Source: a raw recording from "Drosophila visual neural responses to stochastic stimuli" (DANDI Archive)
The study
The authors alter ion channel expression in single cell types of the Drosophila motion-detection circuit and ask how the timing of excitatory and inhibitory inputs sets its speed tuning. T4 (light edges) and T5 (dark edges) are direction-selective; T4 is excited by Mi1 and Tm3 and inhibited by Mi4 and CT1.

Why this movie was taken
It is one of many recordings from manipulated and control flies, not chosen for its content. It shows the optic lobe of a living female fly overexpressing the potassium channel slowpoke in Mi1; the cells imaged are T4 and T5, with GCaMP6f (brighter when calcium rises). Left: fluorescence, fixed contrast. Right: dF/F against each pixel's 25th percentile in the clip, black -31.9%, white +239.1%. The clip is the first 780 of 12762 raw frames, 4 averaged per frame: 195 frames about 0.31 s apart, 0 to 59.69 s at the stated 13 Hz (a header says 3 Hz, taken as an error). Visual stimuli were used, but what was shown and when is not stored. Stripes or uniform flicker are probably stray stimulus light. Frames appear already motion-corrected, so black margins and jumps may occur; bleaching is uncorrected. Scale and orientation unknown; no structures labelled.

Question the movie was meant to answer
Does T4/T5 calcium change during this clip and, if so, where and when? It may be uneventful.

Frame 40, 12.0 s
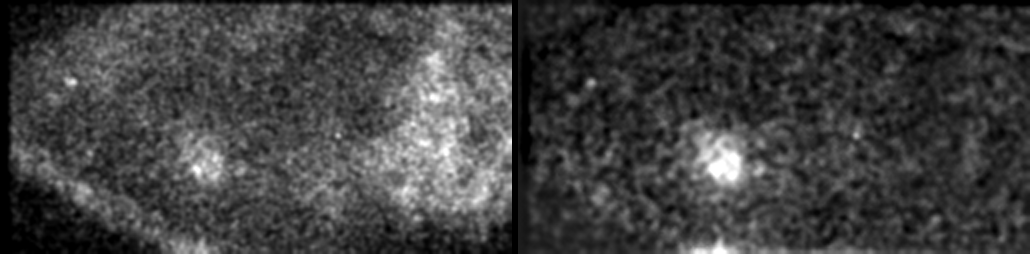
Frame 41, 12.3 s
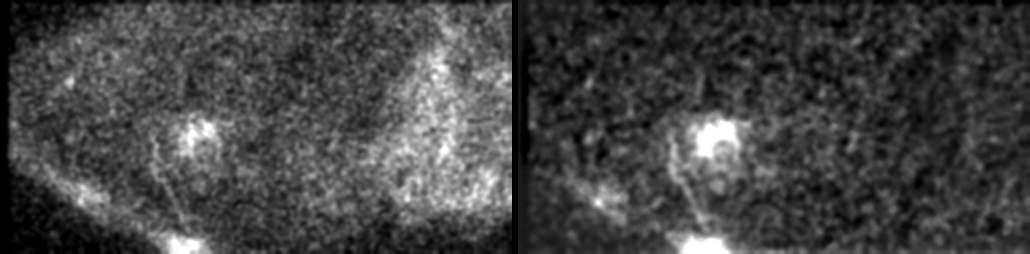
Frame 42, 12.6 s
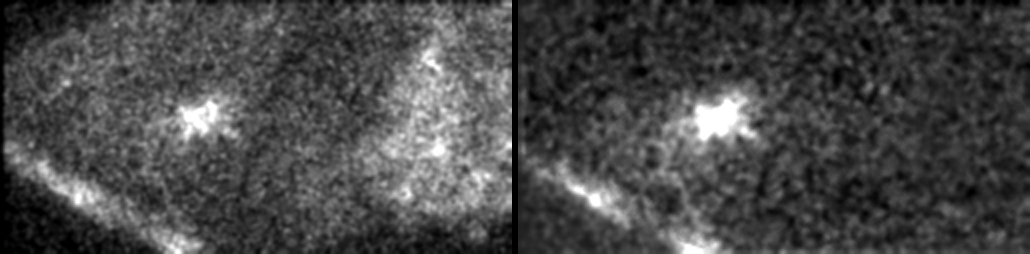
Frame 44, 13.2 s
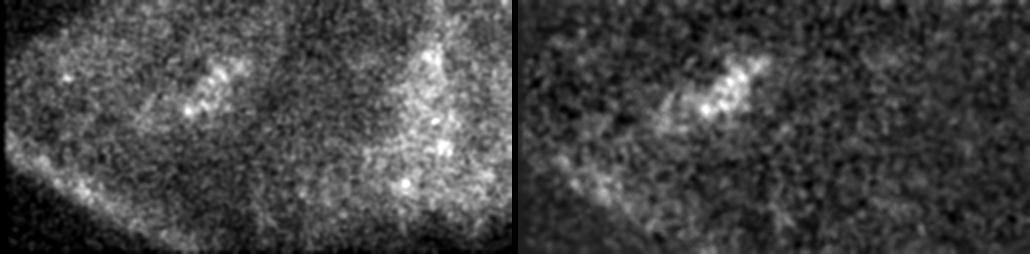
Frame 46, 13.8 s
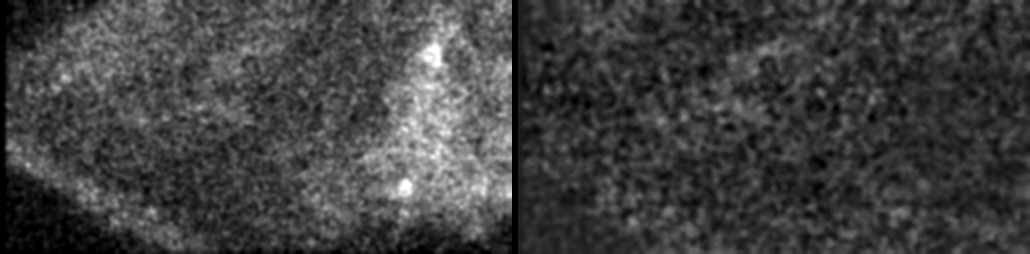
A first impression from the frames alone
Sweep onsets fit a 12 s clock, with toward-margin sweeps about 1.9 s early. The noted onsets are 11.1, 23.1, 33.2, 45.2 and 59.1 s. The three sweeps away from the margin are 12.0 and 36.0 s apart, and the two toward it are 12.0 s apart. All five fit slots of 12 s if reverse sweeps reach these cells about 1.9 s earlier in the slot. The irregular 10 to 14 s spacing then comes from edge direction, not from the cells. This is what a map seeing an off-centre part of the screen would give. The order light-away, dark-away, light-toward, dark-toward and then light-away again suggests a 48 s cycle, seen just once. The period could help recover the missing stimulus record, and a round 12 s mildly supports the 13 Hz time base. Onset times carry about one frame of error.

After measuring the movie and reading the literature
Fly responses follow moving edges every 12 seconds
In this fly, waves of calcium in motion-sensing cells come about every 12 seconds and run one way, then back, as expected if a light or dark edge crosses a screen; the same timing is seen in five other flies, though only three of those allow the full out-and-back test.

Three tests the claim needs could not be run: drift in later slots, comparison with the true stimulus log, and direct timing of the gap between sweeps two and three. One part came out against it: the 1.9 s early arrival is not a constant of direction.

What is seen is a set of five travelling calcium waves in T4/T5 tissue, two running up from the lower margin, two running down and a fifth beginning upward. Comparing the same small patch of tissue, the second wave follows the first by 12.10 s and the fourth follows the third by 12.19 s. The fifth follows the first by 48.15 s, from three frames. Five other flies share the schedule; 12.1-12.4 s spacing holds in 5 of 5 flies where calcium allows it.

If an edge goes out and back, a patch reached late on the way out is reached early on the way back, and the two times add to a constant. This holds in 4 of 6 flies (main movie spread 0.21 s light, 0.14 s dark, about 0.6 s shuffled). In the other two it is no better than shuffling, probably because few positions respond. The offset changes smoothly across the map and becomes negative in 2 of 6 flies, as place predicts and a fixed latency between cell types does not. The reader compared outward onsets at the bottom of the map with return onsets at the top or middle.

Stray light gives the polarity. In the two flies with clean background, it rises in slots one and three and falls in two and four, with spacings of 12.2-12.5 s and a return at 47.9 and 48.25 s; in four flies, including this one, the measure is spoiled by calcium. The spacing sits slightly above 12.0 s, from dark-response latency or unequal slots; I cannot separate these. One fly gave 46.5 s for the return, from six patches. The 48 s cycle is seen once.

Could the processing have made it? The clip is an excerpt of one plane with four frames averaged, so each time carries up to 0.31 s of blur; that cannot create opposite travel or a shared schedule. dF/F against the 25th percentile is not the cause: the left panel alone repeats the timing, and five quiet windows contain no responding patches. The excerpt does limit the cycle claim.

That an edge stimulus caused the waves is inferred. The source paper was unreadable and the record omits timing. The nearest opened paper, PMC13211874, starts T4/T5 recordings with light and dark moving edges to select cells. What is left as new is a timetable for these files, not new biology.

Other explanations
1. Spontaneous rhythm: about 1%; six subject ids share the timing and the background light changes with it.
2. Latency difference between direction subtypes as the whole offset: about 3%; it predicts one constant, but the offset varies by 2-5 s with position in the four flies with a wide map and turns negative in 2 of 6. A small extra latency difference is not excluded.
3. Unequal slots (about 12.2 s light to dark, 11.8 s dark to light): about 15% as a stimulus property. The excess over 12.0 s could equally be later dark responses. Not separable here.
4. Motion correction, averaging or dF/F display: about 1%; see the full report.
5. Stray light taken for sweeps: about 1%; it is diffuse and lasts through the bright slots, while sweeps are local and survive subtraction of the frame median.
6. Chance from hand-read onsets: excluded by location-matched timing, not by the onsets themselves.

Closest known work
PMC13211874 (opened): nearest. Same: T4/T5 recordings always start with ON and OFF edges moving in four directions, used to select T4/T5 responses automatically. Differs: another study and rig, 20 deg/s edges; passages read give no 12 s slots and no forward/reverse timing. Left as new: only the timetable for these files and its use as a position label.
PMC5047565 (abstract only): lobula plate as a topographic map of motion; no forward/reverse timing in the abstract.
PMC5582866 (abstract only): T4 for ON and T5 for OFF motion, four direction subtypes.
PMC6823504 (opened by keyword) and PMC10673857 (opened by keyword): no such edge timing in the passages returned.

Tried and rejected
Stray light as a slot clock in the main movie: failed. Level-crossing sums: printout failed. The 48 s background lag by correlation has a broad maximum (47.1-48.9 s). Mirror test by blocks in rec_15983387 and rec_15982557: no better than shuffle. Row profiles for spacing: noisier than matched blocks. Tests that cannot be run here: later slots in raw frames 781-12762, the true stimulus log, single-cell direction subtype, gap 2 to 3 alone. The 0.6 s and about 21 s brightenings were not explained. 12 s at 13 Hz would be 52 s at 3 Hz; a round value favours 13 Hz mildly and not independently.

